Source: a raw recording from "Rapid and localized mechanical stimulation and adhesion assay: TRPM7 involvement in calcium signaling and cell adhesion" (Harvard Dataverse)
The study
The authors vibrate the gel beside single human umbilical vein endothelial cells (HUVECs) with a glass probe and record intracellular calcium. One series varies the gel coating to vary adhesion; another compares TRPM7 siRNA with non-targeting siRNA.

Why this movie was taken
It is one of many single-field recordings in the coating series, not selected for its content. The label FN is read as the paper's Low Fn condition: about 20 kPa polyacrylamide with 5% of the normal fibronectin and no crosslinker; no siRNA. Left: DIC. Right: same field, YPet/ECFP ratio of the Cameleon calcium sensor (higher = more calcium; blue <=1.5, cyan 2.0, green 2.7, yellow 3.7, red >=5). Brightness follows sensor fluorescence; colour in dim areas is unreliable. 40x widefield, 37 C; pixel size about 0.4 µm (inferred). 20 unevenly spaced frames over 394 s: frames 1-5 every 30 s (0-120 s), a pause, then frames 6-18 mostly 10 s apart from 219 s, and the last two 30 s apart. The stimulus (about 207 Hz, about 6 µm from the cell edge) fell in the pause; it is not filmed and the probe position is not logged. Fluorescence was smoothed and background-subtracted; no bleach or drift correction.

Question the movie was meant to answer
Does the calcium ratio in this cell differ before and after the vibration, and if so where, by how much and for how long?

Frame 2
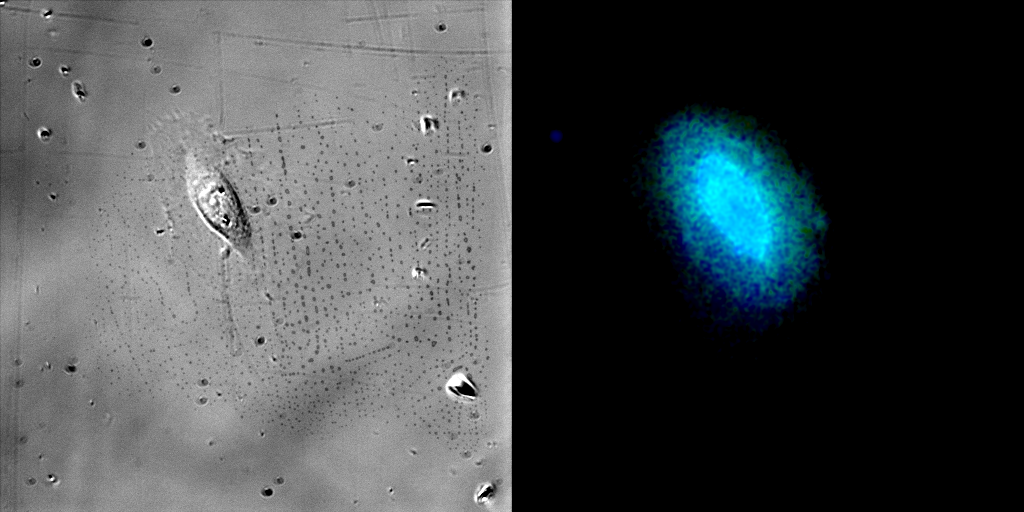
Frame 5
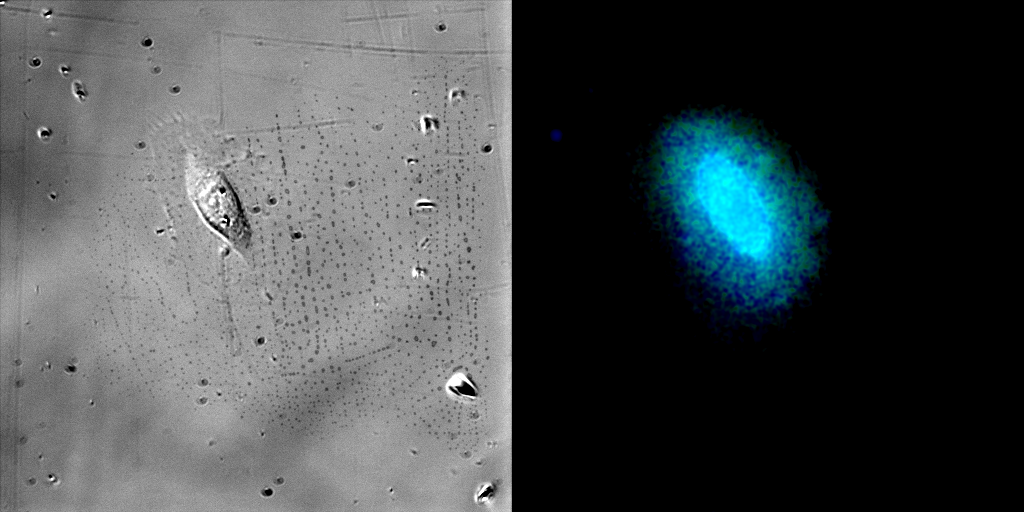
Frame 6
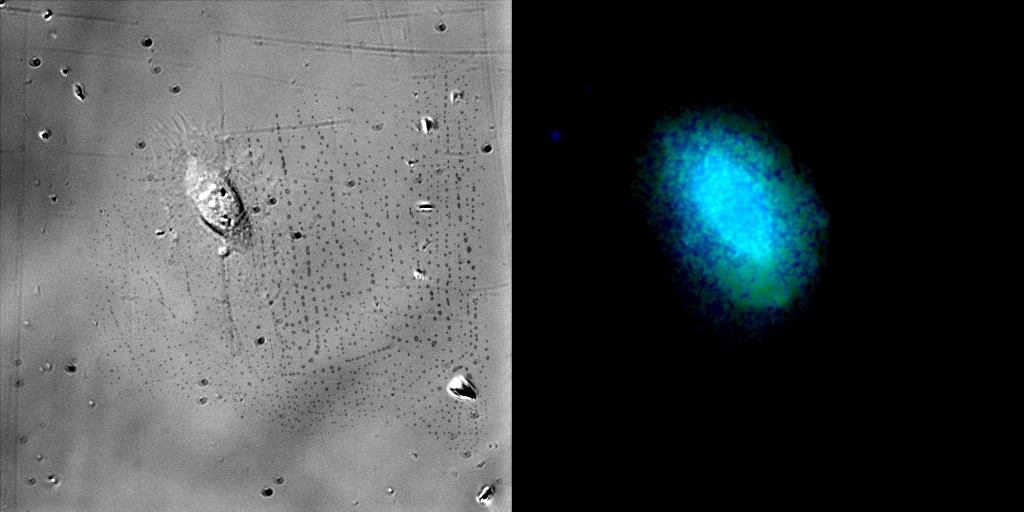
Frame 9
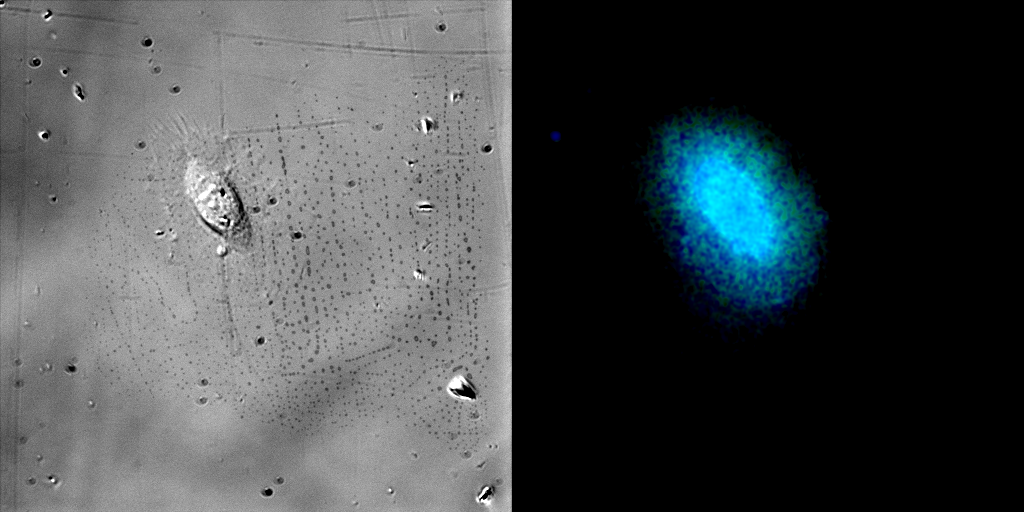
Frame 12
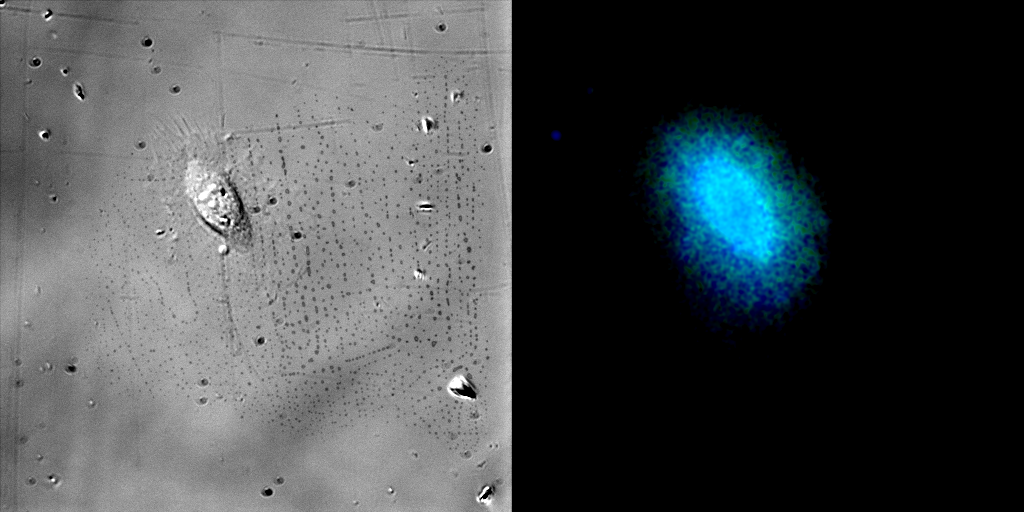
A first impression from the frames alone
One-sided calcium rise in the lamella after vibration fades without spreading to the body. In the frames, the lamella beyond the tapered end goes from its baseline mottled low ratio (83 s) to a broad raised patch (104 s), which is weaker at 124 and 145 s and back near baseline by 166-187 s. The body stays level. From the notes, the patch goes from about 1.7 to 2.1 and the rise fades over about 25 µm. Inference: entry through stretched membrane on one side, balanced by extrusion and buffered diffusion, could account for a rise of this reach and lifetime without ER amplification. It shows that a weakly attached cell can still respond over a small fraction of its area, which a whole-cell average would nearly hide. The patch's ratio also changes independently of the body, so the dim halo is at least partly real cytoplasm and not only blur from the body.

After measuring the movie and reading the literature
Brief local calcium rise beside the vibrated gel
In the first frame after the gel was vibrated, the calcium ratio was about 17-19% above baseline at one end of this one weakly attached cell and it faded within about 25 seconds without reaching the cell body, a local response that its authors already describe as typical.

Untested first: there is no sham run, raw YPet/ECFP image, drug treatment or logged probe position for this cell. The cause and the calcium's route are therefore inferred.

What is seen, in one cell after one stimulus: in the first frame after the pause the ratio is raised only past the lower tapered tip, from about 1.75 to 2.08 (+18.6%; +16.8% on held-out tiles). It is about +8% for the next two frames and at noise level 25 s after that first frame. The near third of the cell rises 7.8%; the middle and far thirds do not. The largest noise box in pre-stimulus frames is 9.9%, so frame 6 (20.4%) is clear and frames 7-8 (12.6, 12.1%) are modest as maxima, though they stay at the same end. The reader's seconds are wrong: frames 6-10 are 219-254 s.

The rise falls toward the body with a length constant near 12 µm on an inferred pixel size, and the whole-cell mean moves only 1.5%. Smoothing and widefield blur shape that profile but do not create a one-ended transient. DIC and brightness changes near the tip outlast it, so shape alone does not explain it.

A one-sided rise follows stimulation in 5 of 5 siblings. Only 2 of 5, one low-fibronectin and one fully coated, are as confined as this cell; 3 of 5 spread. Confinement is therefore not particular to weak attachment. Against a stimulus link, 1 of 6 cells has a large unprompted rise late in its movie; none of the 6 has one before stimulation. The channel reconstruction is mixed and does not settle reciprocity.

The best reading is a small local calcium response to strain near the probe (88%). Entry without much store amplification (65%) rests on the group's earlier paper, PMC3203865: local responses in 20% of controls, most responses abolished by EGTA, mainly local ones after thapsigargin or U73122.

The nearest paper is the source itself. It calls a transient rise near the probe, weaker at distance, the usual response, and scores a region near the probe and not the whole cell. It also reports that low-fibronectin cells respond. What is left as new is one cell's numbers. The finding is real and ordinary for this dataset.

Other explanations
1. Dim-pixel noise or background-subtraction error (about 3%). For: single-box noise reaches 9.9%, and frames 7-8 are only a little above it. Against: held-out tiles give +16.8, +8.1, +7.7%; pixels in all three brightness bins of the patch rise; other rims move about 2% or less.
2. Focus, shape or motion artefact (about 5%). For: tip DIC correlation with frame 5 falls from 0.96 to 0.83 at frame 6 and lower-left fluorescence stays about 8-10% brighter. Against: these outlast the ratio change, and a 4-px fluorescence shift at frame 20 moves the patch ratio only +1%.
3. Spontaneous event coinciding with the pause (about 4%). For: 1 of 6 cells, FN 04-23 C5, has a large late rise at frame 18 (407 s), far third +41%, with no stimulus logged then. Against: none in the pre-stimulus frames of 6 of 6 movies, whereas 6 of 6 have a focus in the first post-stimulus frame.
4. Small store release near the probe contributes (about 30%, compatible with the main account). Not testable here.
5. Membrane micro-injury (about 5%). AFM deformation of osteoblasts gives local rises with about 2 s recovery and injury gives global ones (PMC4168753); a different cell and stimulus.

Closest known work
Nearest: PMC4422584 (opened): same dataset, local transient near the probe described as typical. Left as new: only this cell's spatial and time numbers.
PMC3203865 (opened): same group, HUVEC, Cameleon, vibrated gel. Local responses, with 'little or no response at the distal part of the cell body', in 20% of controls and in most cells after thapsigargin, U73122, Gd3+ or ML-7; EGTA abolished most. Differs: fully coated gel, horizontal vibration, probe 13 µm away.
PMC4168753 (opened at passages): AFM deformation of osteoblasts, local rises with about 2 s recovery.
PMC6685976 (abstract only): Piezo1 calcium flickers from the cell's own traction.
PMC4337650 (abstract only): force-induced membrane and ER calcium signals in stem cells.

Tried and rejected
Raw-channel reciprocity cannot be run. Reconstruction from displayed brightness is mixed. In unclipped patch pixels in frame 6, YPet +15% and ECFP -3% if brightness follows YPet+ECFP, or ECFP -9% if it follows YPet; if it follows ECFP, both rise. Against reciprocity: reconstructed ECFP in the patch core stays low in frames 9-10 after the ratio recovers, and in sibling FN 04-27 C7 both channels come out raised under the YPet+ECFP and YPet mappings. Brightness also changes with cell shape. The reader's refutation test stays open.
Tip collapse as cause: the DIC change across the pause is not larger relative to background than other steps (0.92 against 0.94-1.52).
Entry-diffusion-extrusion fit: too few time points.
'Halo is partly real cytoplasm': the patch changes while the body does not, so its light is not all body blur; no fraction can be assigned.
Processing: the display was smoothed (sigma 1.5 px) and I averaged further. That can widen the patch and shape the length constant, but cannot create a rise at one end in three consecutive frames; the colour floor at 1.5 clips low baseline pixels and so understates the rise. Uneven sheet labels did produce the reader's wrong times.

